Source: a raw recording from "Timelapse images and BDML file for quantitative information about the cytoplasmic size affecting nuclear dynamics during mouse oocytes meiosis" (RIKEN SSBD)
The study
The authors follow live mouse oocytes with normal, experimentally halved or doubled cytoplasm through meiosis I by 3D confocal time-lapse, to test how cytoplasm size affects the acentrosomal spindle and chromosome alignment.

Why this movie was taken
It is one recording of many, a control oocyte to compare with the halved and doubled ones. Any sham handling is not recorded. Left: chromosomes in magenta and spindle microtubules in green; both identities are inferred from appearance, as the archive names only EGFP as a label. Right: transmitted light, same field. The field is about 53 µm wide around the chromosomes, smaller than the cell; 0.166 µm per pixel. The interval is not recorded; companion recordings use 5 min, which would make it about 670 min (inferred). Time of nuclear envelope breakdown is not recorded. The fluorescence is the authors' z-projection, so depth is lost; it was lightly smoothed and shrunk, with one fixed contrast per channel. Whole-field shifts may be the microscope re-centring on the chromosomes (inferred), not cell movement.

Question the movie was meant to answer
How do the spindle and chromosomes change in organisation and position over meiosis I in a control oocyte?

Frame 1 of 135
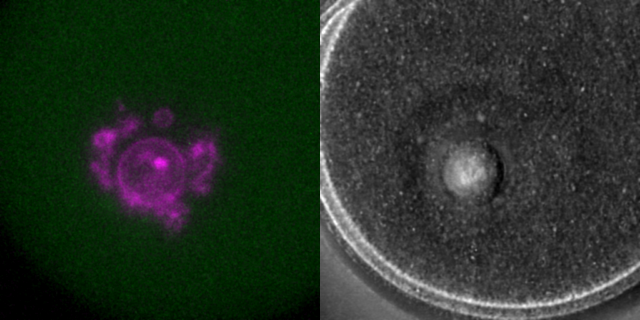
This is a fully grown mouse oocyte at the very start of meiosis I, its nucleus (the germinal vesicle) still acting as a separate compartment. Such oocytes wait in prophase I with 20 bivalents, pairs of homologous chromosomes joined by crossovers. When Cdk1 becomes active, the chromosomes condense and the nuclear envelope breaks down. With no centrioles, the oocyte builds its spindle from many microtubule-organising centres and chromatin-driven assembly, sorting them into two poles over hours. The spindle then normally moves to the cortex, so that anaphase discards half of the homologues in a small polar body.

Here the chromatin forms irregular clumps spread over about 20 µm, around a large nucleolus that it also rims; the brightest spot is probably clustered centromeric heterochromatin. Transmitted light shows the nucleolus as a compact sphere in a granule-poor halo. The presumed microtubule label is about 20% weaker over the nucleus even in projection, so the envelope probably still excludes it. Two faint patches beside the nucleus, with little chromatin in them, are probably perinuclear organising centres, which in other mouse oocytes are stretched along the envelope before it breaks down (PMC4501430). No spindle exists yet.

This control sets the normal course of spindle assembly, chromosome alignment and positioning, against which the study compares halved and doubled cytoplasm.

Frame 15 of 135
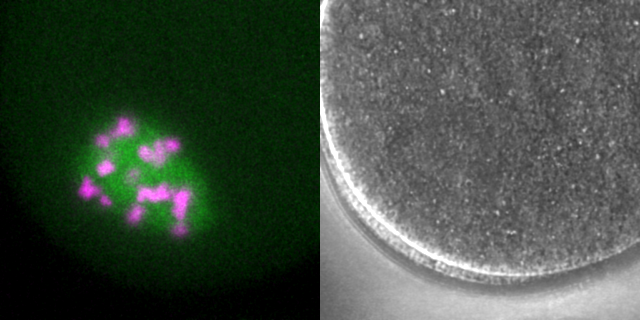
The oocyte has completed nuclear envelope breakdown and is in early prometaphase, building a microtubule mass among its condensing bivalents. The step is abrupt: at frame 3 the nucleolus, its chromatin rim and the gap in the presumed microtubule label are all present, and at frame 4 all three are gone, so a shift of focus alone is unlikely. Their joint loss fits rising Cdk1 activity.

The chromatin first draws together, from about 21 to 16 µm across, as strands shorten into distinct bodies. Small patches of presumed microtubules sit beside the nucleus at frames 2-3, and two foci lie at the edge of the chromosomes at frame 5. These are probably organising centres. From frame 6 the signal climbs steeply among and beside the bivalents and by frame 8 forms one mass, consistent with organising centres plus chromatin-driven (Ran-GTP) nucleation.

As the mass enlarges, the bivalents spread again to roughly 20 µm, many near its edge. Microtubules are probably pushing them outward, as known in mouse oocytes. By frame 15 the mass is slightly elongated, but there are no clear poles and no metaphase plate.

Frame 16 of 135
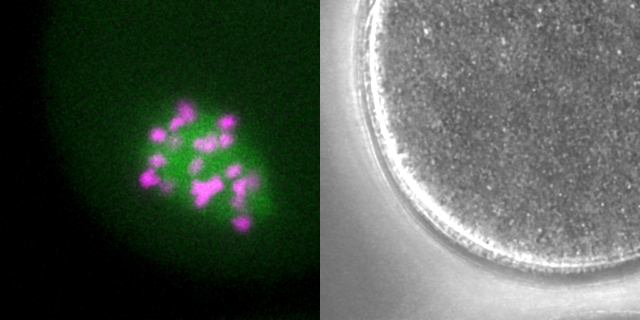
The oocyte remains in early prometaphase, its bivalents still being rearranged by a microtubule mass without clear poles. Most chromosomes keep their relative places near the edge of that mass, but a few change neighbours by about 1-2 µm: one body comes away from the lower row, while another that lay just beneath it now merges with the row in projection. The cluster's longest span may grow slightly, by 1-2 µm, which is consistent with continued outward pushing but too small to confirm from one interval, and overlap or rotation in depth could contribute.

These independent shifts suggest that individual bivalents are handled by changing microtubule contacts, probably before stable end-on kinetochore attachment. The presumed microtubule signal barely changes. Chromosomes and cell edge shift together by roughly 8-10 µm, so this is most likely stage re-centring, not spindle migration.

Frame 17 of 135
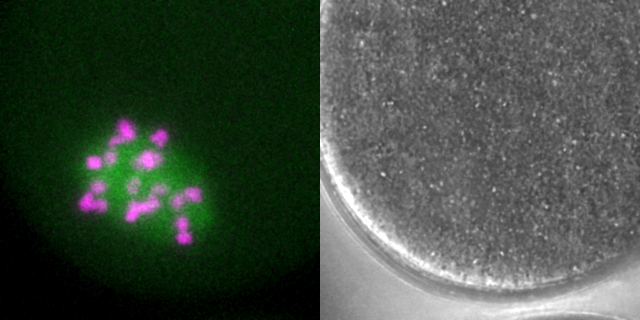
The oocyte is still in early prometaphase, and its microtubule mass keeps rearranging individual bivalents without expanding the whole set. The cluster's longest span stays near 23 µm, so the slight growth suggested last time does not continue.

Measured against their neighbours, most chromosomes keep their places. One upper body now overlaps the central one after an apparent inward move of about 2 µm, and another inner body drifts by a similar distance. In the lower outer group, one body separates from its neighbours and comes to lie against the outermost one. Such mixed directions argue against one uniform pull and probably reflect changing lateral contacts with microtubules, although tilt or overlap in depth could mimic some of them.

The presumed microtubule signal still fills the space among the bivalents, with no clear poles or plate. Cluster and cell edge shift together by about 11 µm, again fitting re-centring: the distance to the cortex hardly changes, so spindle migration is not evident.

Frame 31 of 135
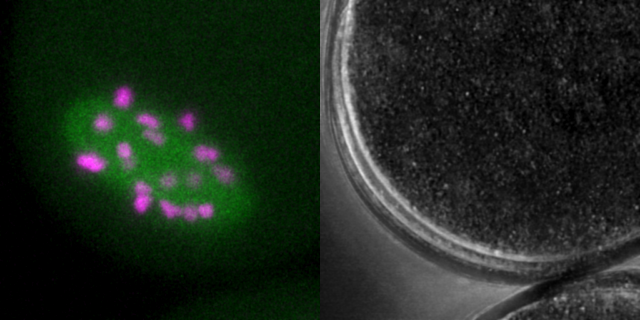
The oocyte has turned its microtubule mass into an elongated, probably bipolar spindle, and the bivalents are being redistributed along it. The presumed microtubule signal lengthens steadily from roughly 26 µm to about 31 µm by frame 22 and 36 µm by frame 27, then stops. Its width hardly changes, so this is elongation rather than growth in all directions. It probably reflects antiparallel sliding by kinesin-5 and sorting of organising centres to two ends, as known in mouse oocytes. The ends remain broad, with no focused poles.

The bivalents do not follow that stretch as a block. At frames 20-24 a few lie near one end, separated from the main group; by frame 26 the spacing is more even, and by frame 31 both spindle tips extend beyond the chromosomes. Many line the spindle's sides, consistent with chromosomes carried along its surface by chromokinesins and lateral contacts. They are not yet congressed into a plate, so this is still prometaphase.

The spindle lies roughly parallel to the nearest cortex, its chromosomes centred about 16-17 µm away, so any migration over this interval is too small to be sure of.

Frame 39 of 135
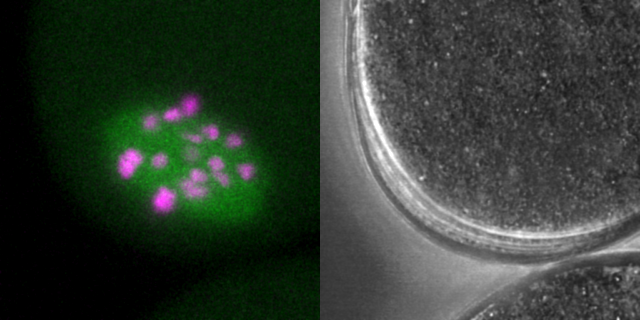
The oocyte is in prometaphase and probably starting to gather its bivalents toward the spindle middle, though no metaphase plate has formed. Several bodies that lined the spindle's cortical side regroup nearer its middle by frames 34-36, while others stay close to each end. Then, between frames 36 and 38, the whole set tightens along the spindle axis by about 5 µm, to roughly 19 µm. This probably reflects kinetochore motors and chromokinesins moving bivalents off the ends, as known in mouse oocytes, before most have stable end-on attachments.

The presumed microtubule signal keeps its broad, unfocused ends but shortens from about 36 to 31 µm while getting slightly wider. Part of the chromosome tightening may therefore be the spindle itself contracting. The oocyte's edge changes focus in transmitted light over the same frames, so tilt in depth could account for part of both.

One spindle end comes about 2 µm nearer the cortex and the other moves slightly away, while the chromosomes' centre approaches by no more than about 1 µm. Early migration is possible but not clear from this interval.

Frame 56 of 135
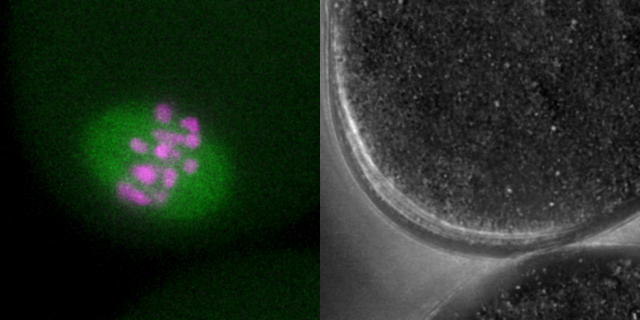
The oocyte has congressed its bivalents into a broad band across the spindle middle, reaching late prometaphase or an early, still loose metaphase. The gathering seen at frames 36-38 did not last: at frame 42 the bodies again span about 24 µm along the spindle. They then close quickly to about 13 µm by frame 47 and only slowly to about 11 µm by frame 56, a change too large and sustained for tilt alone.

At frame 47 many lie around a sparser centre, resembling the "prometaphase belt" described in mouse oocytes. One bivalent stays out on the spindle's flank through frame 50, then lies closer to the band. Chromokinesins and lateral kinetochore contacts probably drive the fast phase, with slower attachment correction following.

The presumed microtubule signal shortens from about 33 to 27 µm, keeping broad ends; balanced kinetochore attachments may contribute, but so may tilt. The spindle stays roughly parallel to the nearest cortex but is edging toward it sideways: its chromosomes lie about 14.5 µm away, against nearly 17 µm in early prometaphase. This is slow, and a spindle normally leads with a pole, so passive drift cannot be excluded.

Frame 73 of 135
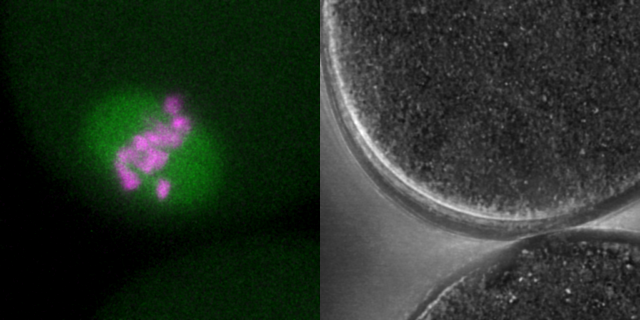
The oocyte tightens its loose band into a metaphase-like plate, but does not hold every bivalent there. The band narrows from about 11 µm along the spindle axis to roughly 6-8 µm by frames 61-62, as scattered bodies join a compact row. At frames 65-66 one bivalent sits about 7 µm off the plate toward one spindle end, is closer at frame 67 and is back or hidden in projection by frame 68. Another, at the band's cortical edge, stands 5-7 µm off from frame 68 to frame 73, on the same side.

Such excursions probably reflect continuing attachment correction, with Aurora kinases releasing poorly tensioned kinetochores; in mouse oocytes stable end-on attachments build up slowly over metaphase I. Rotation in depth could mimic some of the narrowing, but less easily the movement of single bivalents.

The presumed microtubule signal stays broad-ended and about 26-28 µm long, little changed. Lying parallel to the nearest cortex, the spindle keeps creeping toward it: its chromosomes come from about 14.5 to 12.5-13 µm away. Actin-based transport would fit, though actin is not labelled. There is no homologue separation.

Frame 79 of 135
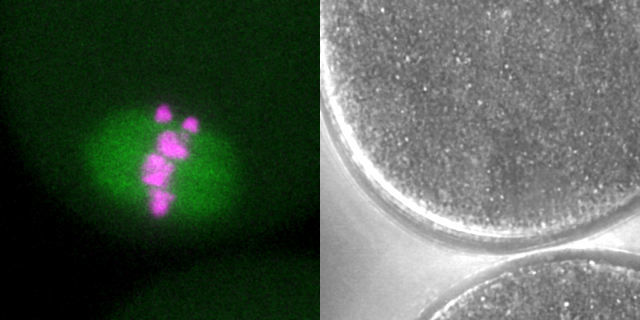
The oocyte is still refining its metaphase-like plate: bivalents drop out and return while the row they rejoin becomes narrower. The bivalent that stood apart at the cortical edge is back in line by frame 76. Another then strays toward the opposite spindle end, reaching about 5 µm from the plate at frame 77, and is mostly reabsorbed by frames 78-79.

Because excursions now occur toward both ends, a steady one-sided pull on the plate is unlikely. Repeated release and recapture of poorly tensioned kinetochores fits better, though the attachments themselves are not seen. By frame 79 most chromatin forms a row about 5 µm wide, with two separate bodies at its inner edge, so alignment is not yet fully settled.

Spindle and plate turn together by roughly 15-20° relative to the cell edge, while spindle length stays near 28 µm. This may be passive turning by the cytoplasm or tilt; it brings no clear approach to the cortex. Anaphase has not begun.

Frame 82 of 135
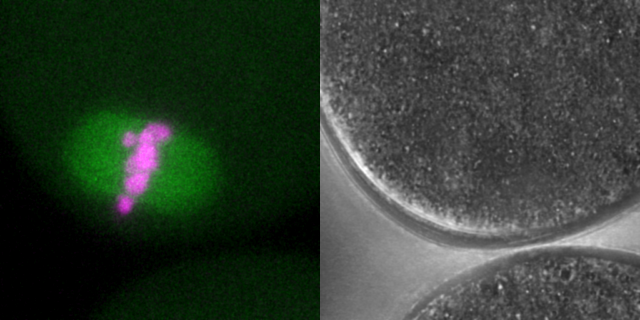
The oocyte closes its metaphase plate further, but one bivalent at the inner edge is still not aligned. Of the two bodies that stood apart there, the one on the side away from the nearest spindle end is linked back to the row through frames 80-81 and merges with it by frame 82. The other stays separate, now beside the row rather than beyond its end, and about 4 µm off toward the opposite pole. Probably its kinetochores still lack balanced tension, while its former neighbour has been captured.

Gaps between the chromatin groups also close, and the row narrows from nearly 6 to about 4 µm, with one body in line at the cortical edge. Row and spindle axis rock together by less than 10° and return, so the plate stays close to perpendicular to that axis throughout. Bivalents therefore seem to be settling individually within a spindle that keeps its orientation, although overlap in depth could hide some gaps.

The presumed microtubule signal stays about 27 µm long and broad-ended. There is no clear approach to the cortex in this short interval and no homologue separation.

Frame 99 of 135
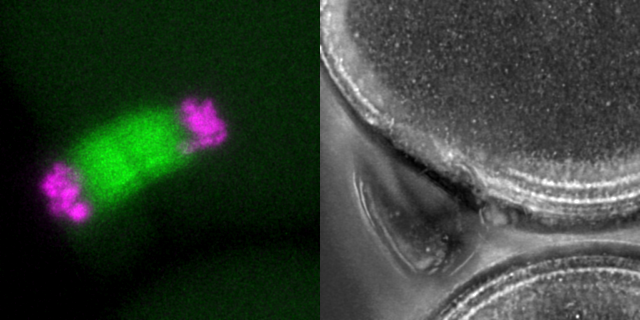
The oocyte has completed its alignment, entered anaphase I and begun extruding a polar body. Bivalents still strayed from the plate at frames 92-93, but at frames 94-95 all are drawn into one row, and only then do homologues part: two sets about 11 µm apart at frame 96, 20 µm at 97 and 25 µm at 99. APC/C has probably triggered securin and cyclin B destruction, freeing separase to cut arm cohesin. One chromosome body trails the oocyte's set by about 4 µm at frame 97 and has nearly caught up by 99.

The spindle begins anaphase parallel to the cortex, its chromosomes only about 11 µm from it after a slow sideways approach, and lengthens from about 26 to 31 µm. At frame 97 the cortex bulges beside each set, with a notch facing the midzone. One bulge then withdraws as the axis swings some 40°, and one set enters the other. In activated metaphase II eggs, furrow ingression and attraction of chromosomes to the cortex rotate a parallel spindle in this way (PMC8448345); the same cause here is a guess.

The presumed microtubules form a bright bundle with a thin central gap typical of a midzone, though both channels brighten, so depth may contribute. Cytokinesis is not complete.

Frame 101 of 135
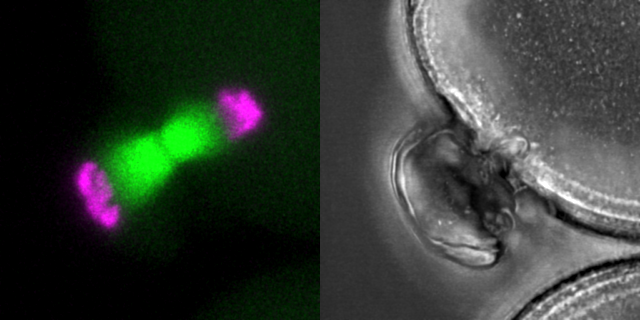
The oocyte is now mainly constricting between its two chromosome sets, whose separation has slowed sharply: they part by only about 2 µm, from 25 to 27-28 µm, by frame 101. Meanwhile the presumed midzone bundle is pinched at its centre from roughly 11 to 6 µm across, giving an hourglass whose waist lies at the neck of the protrusion. An actomyosin ring, probably positioned by centralspindlin and RhoA signalling from the midzone, would gather the antiparallel microtubules in this way. The bundle brightens beside the waist, which fits denser packing, and the thin central gap persists, perhaps where overlap proteins exclude the label.

The polar-body set packs into a flat bar and the oocyte's set into a compact clump, with individual chromosomes harder to distinguish. The axis turns only a few degrees more, so the earlier swing has largely ended.

The protrusion becomes rounder, with small blebs at its base probably reflecting strong cortical contraction. Microtubules still connect the two sides, so abscission is not shown.

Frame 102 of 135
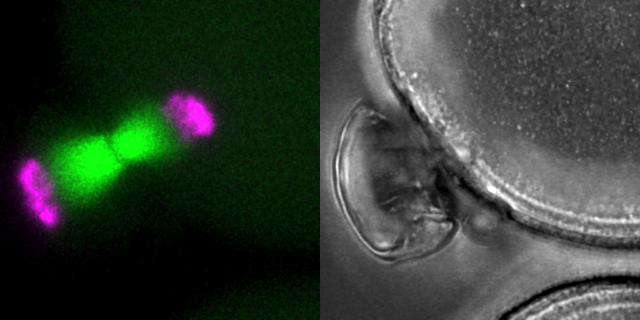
The oocyte continues late anaphase/telophase I, with most of the midzone pinching already done. The bundle's waist stays near 5-6 µm, while the chromosome sets move apart by only about 1 µm, to roughly 28 µm. This is too small to distinguish securely from tilt, so any remaining anaphase B is slow.

The presumed microtubule signal weakens in the outer parts of both lobes, mainly on the oocyte side, but stays strong beside the thin central gap. Microtubules may be shortening away from the chromosomes while those bundled at the midzone, probably by PRC1 and kinesins, persist. A change in depth could also dim them.

The polar-body set becomes a slimmer, smoother bar. The polar body looks flatter-sided against an oocyte margin now seen nearly unbroken, and its basal blebs are less evident. Ring closure could contribute, but focus has clearly changed and microtubules still span the neck, so abscission remains unproven. Both cells shift together by about 8-10 µm, fitting re-centring.

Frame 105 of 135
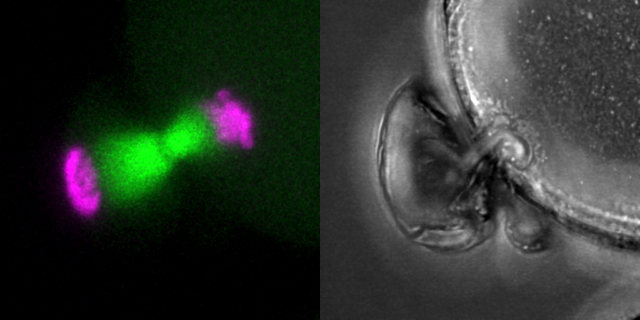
The oocyte is in telophase I, holding its chromosome sets apart while the midzone between them is slowly remodelled. The sets are about 27 µm apart, versus 28 µm before, so no elongation shows over this interval and a slight tilt could explain the loss.

The presumed microtubule bundle narrows slightly at its waist, to about 4-5 µm, and keeps its central gap. Its two halves behave differently: the oocyte-side lobe shrinks and loses nearly a fifth of its signal, while the polar-body lobe keeps its size and most of its signal. Microtubules are probably being lost first on the oocyte side, where more cytoplasm surrounds them, although depth may contribute.

A narrow, folded connection to the oocyte is visible by frame 105, close to that waist. The nearly unbroken margin at frame 102 was therefore probably a focal effect, not closure. A neighbouring basal bleb grows clearer, perhaps reflecting continued cortical contractility.

The polar-body set changes from a bar to an oval with a dimmer centre, probably a flat disc turning to reveal peripheral chromosomes. The oocyte's set becomes more irregular, but no nucleus forms. Abscission is not shown.

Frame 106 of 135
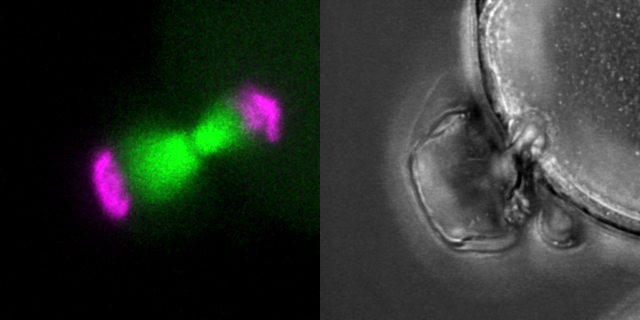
The oocyte remains in telophase I, with its divided spindle almost unchanged. The chromosome sets stay about 27-28 µm apart and their axis turns by only about 3-4°, so any lengthening is below what one interval can show. The presumed midzone bundle keeps its central gap and a waist of roughly 4-5 µm. The ring is therefore probably closing only slowly around tightly bundled antiparallel microtubules, and abscission is still not shown.

Both chromosome sets look narrower. The polar-body oval loses much of its dimmer centre, and the oocyte's clump becomes a bent bar. Probably both are discs of packed chromosomes seen more edge-on, so a small rotation explains this better than sudden compaction. No nucleus forms.

The polar body's outline becomes more angular and appears shorter, perhaps through cortical tension, but a faint outer contour where it was rounder suggests a change of focus. The basal bleb persists. Chromosomes, bundle and oocyte margin shift together by about 5 µm, fitting re-centring.

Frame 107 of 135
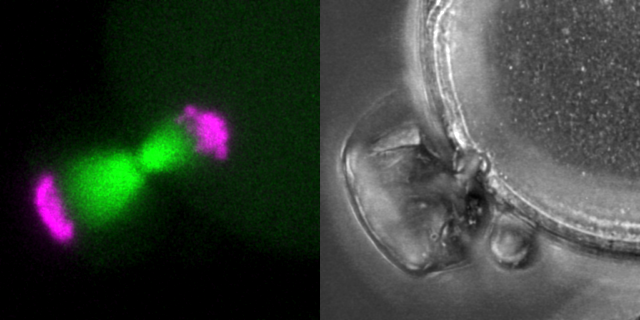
The oocyte remains in telophase I, its two chromosome sets now about 29 µm apart, a gain of about 1 µm. Both sets are seen slightly more edge-on, but the discs were never far from edge-on, so tilt can explain only a small part of the gain; slow elongation of the midzone or outward shift of the polar body is possible. The presumed midzone bundle keeps its thin central gap and a waist of roughly 4 µm, so stable antiparallel microtubules probably still occupy the neck and slow the ring.

The polar body's outline is rounder again and takes in the former faint outer contour, so the angular, shorter shape at frame 106 was mostly a focal effect rather than cortical tension. The neck structure looks smaller and the oocyte margin more continuous behind it, but focus has changed there too; closure and abscission remain unproven. The basal bleb persists.

The polar-body set stays a slim bar, while the oocyte's set is again an irregular clump with a thin extension beside the bundle, probably a slight rotation. No nucleus forms. Both cells and chromosomes shift together by about 10 µm, fitting re-centring.

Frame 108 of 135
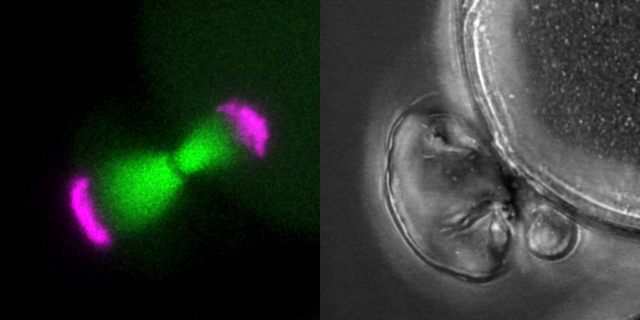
The oocyte remains in telophase I, still linked to its polar body by the presumed midzone bundle, whose waist has hardly narrowed (about 4-4.5 µm) and whose central gap now shows as a straighter, clearer band. Overlapping antiparallel microtubules probably still resist ring closure there.

The chromosome sets are about 30 µm apart, another gain of about 1.5 µm. Separation has risen in every frame since 105, by more than 3 µm in all, and the facing edges of the two sets part as well. The polar-body bar is seen more side-on, but foreshortening of that size would need a tilt that showed the disc far broader than the oval at frame 105. Slow late elongation is therefore likely, either by sliding in the midzone or by the polar body moving outward.

Both sets curve like caps around the outer ends of the bundle, the polar-body set as a slim arc and the oocyte's as a crescent. Chromosomes probably remain packed against spindle-end microtubules, and no nuclei form. The polar body is smoothly rounded, its basal bleb persists, and the neck fold is less visible; focus changed, so abscission remains unproven.

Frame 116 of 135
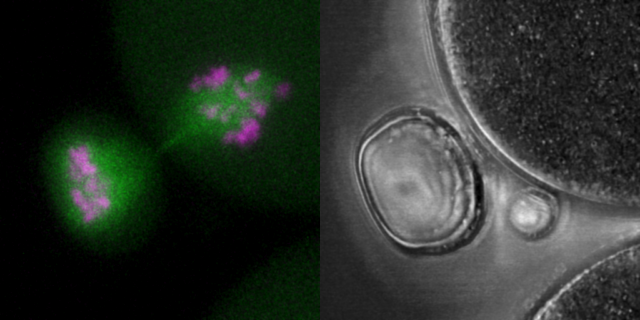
The oocyte is leaving telophase I and probably entering prometaphase II, dismantling the midzone while its packed chromosomes loosen into separate bodies, without nuclei forming. The chromosome sets first go on parting slowly, to about 32 µm at frame 111. The presumed midzone bundle then loses its clear central gap and fades, its neck narrowing from about 4 µm to 3 µm by frame 113 and 2 µm by frame 114. By frame 115 only a faint thread remains, mainly on the oocyte side, weaker still at frame 116. Rising Cdk1 activity could both dissolve the antiparallel bundles and prevent nuclear reassembly.

The oocyte's crescent loosens first, from frames 111-112, into bodies spread over about 16 µm around diffuse microtubule signal, probably an early meiosis II spindle. The centres of the two sets come back to 28 µm apart by frame 116, but their outer edges do not retreat: the oocyte's chromosomes spread back toward the neck as the crescent opens. The polar-body set follows, but stays more clumped as its microtubule signal becomes diffuse.

The polar body loses its folds and becomes a smooth oval, fitting cortical relaxation and sealing. Abscission is likely near, but a fading thread cannot prove it.

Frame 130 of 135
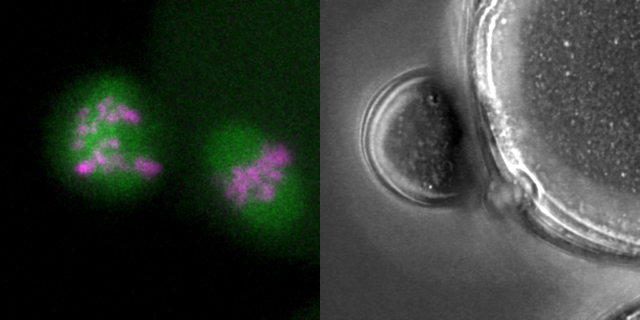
The oocyte enters meiosis II and builds a second spindle, while its polar body does not. By frame 118 the last microtubule thread across the neck is gone, so abscission has probably occurred, though the membrane seal is not resolved. The oocyte's presumed microtubule signal is already an ellipse about 21 µm long, with chromosomes scattered through it and one beyond its inner end. By frames 119-120 they gather across the middle of this bipolar-looking spindle, far faster than in meiosis I, probably because Cdk1 activity stays high and chromosomes enter already condensed. As they do, the oocyte's set moves toward the neck, to about 22 µm from the polar body's. The band then persists but stays ragged, with no segregation, as expected of an approach to metaphase II arrest.

The spindle turns from pointing toward the neck to lying along the cortex; the whole pair also rotates, so only part of this is spindle reorientation.

The polar body's chromosomes instead spread into an open arc about 15 µm across within diffuse signal. Its small share of spindle-organising material may be insufficient, but this is a guess.

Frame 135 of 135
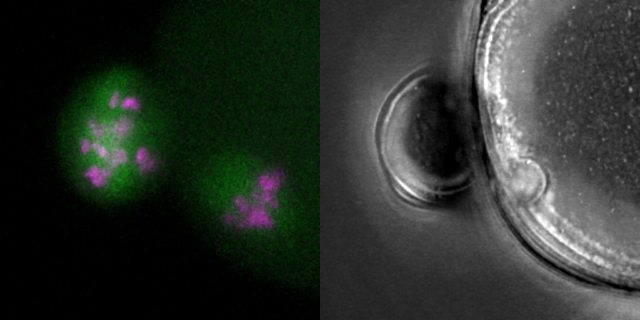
The oocyte holds its meiosis II spindle at the cortex without segregating chromosomes, consistent with approaching metaphase II arrest, in which Emi2 is known to restrain APC/C. Its ragged band tightens to about 6-7 µm along the spindle by frames 131-132 and, apart from one looser frame, stays near that width; it is not yet a clean plate. Chromosome and presumed microtubule signal in the oocyte both fade gradually over these frames and drop further at frame 135, while the polar body's do not. The spindle has probably drifted partly out of the imaged depth rather than disassembled.

The polar body's chromosomes no longer form an open arc but lie as separate clumps through diffuse microtubule signal, with no plate or nuclei. This supports failed spindle organisation, perhaps with persisting Cdk1 activity. One clump fades at frames 131-132 and returns at 133, so clump counts are unreliable.

The two sets lie about 26-28 µm apart with no microtubule bridge, supporting separation. A round, roughly 6 µm body beside the oocyte margin persists, probably a bleb or fragment.

The recording thus ends with meiosis I completed after full alignment was reached late, and meiosis II unfinished.

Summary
The oocyte separates homologues with a spindle built without centrioles, while its cortex cuts off a small polar body. Times assume the inferred 5 min interval, counted from recording start. The nucleus still excluded the presumed microtubule label until 10 min (frame 3); nucleolus and gap were gone at 15 min (frame 4), so the envelope broke down between them. Microtubules grew among the chromosomes from about 25 min, and the mass elongated into a probably bipolar, broad-ended spindle by about 130 min. Bivalents scattered along it, then gathered mainly at 205-230 min (frames 42-47); a plate tightened from about 300 min, while single bivalents left and returned until 460 min. All were aligned at 465-470 min (frames 94-95).

Homologues had separated by 475 min (frame 96). At 480 min (frame 97) the cortex bulged beside both sets; one bulge withdrew and the other became the polar body as the spindle swung round. The midzone pinched into an hourglass, and the sets reached 32 µm apart at 550 min. The bundle then faded to a thread and was gone by about 585 min, so abscission probably followed. No nuclei formed. The oocyte had a bipolar-looking second spindle by about 590 min (frame 119), and its chromosomes had not segregated at 670 min.

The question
Largely answered for this cell. Organisation is clear in sequence: microtubule mass (frames 6-15), elongation (16-27), congression (42-56), plate with stray bivalents (61-93), full alignment (94-95), anaphase and cytokinesis (96-117). The spindle shortened from about 36 to 26-27 µm as bivalents aligned, although tilt may contribute.

Position also changed. The chromosomes' centre came from nearly 17 µm to about 11 µm from the nearest cortex between frames 15 and 95, slowly and with the spindle parallel to the cortex throughout. A second control shows a similar approach. The axis then swung about 40° between frames 96 and 99. Projection and a field smaller than the cell limit the absolute distances, and whether actin drives the approach is not reported here. One cell cannot show the effect of cytoplasm size.

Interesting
1. The parallel spindle raised two bulges, and one was abandoned as the spindle rotated (frames 97-99). Two empty protrusions, one of which becomes the polar body after rotation, are described for meiosis II (PMC6168559); in that study most meiosis I spindles began anaphase perpendicular to the cortex. The second control also bulges twice. The events are sure; which force decides the winner is a guess. Test: image actin and myosin while tilting or holding the spindle before anaphase.

2. Bivalents strayed until frame 93, yet all were aligned for two frames before separation, and one body still trailed the oocyte's set at frame 97. Alignment may have released the checkpoint, although in mouse oocytes a few misaligned bivalents are reported not to block division (PMC3898714). Order fairly sure, cause a guess. Test: image Mad2 and securin at shorter intervals, then score segregation.

3. The polar body's chromosomes stayed scattered in diffuse microtubule signal, while the oocyte's formed a band (frames 119-135); the second control shows the same contrast. The polar body's share of organising centres or cytoplasm may be too small. The difference is sure, its cause is not. Test: label pericentrin, compare polar bodies of different sizes, and measure Cdk1 activity in both cells.

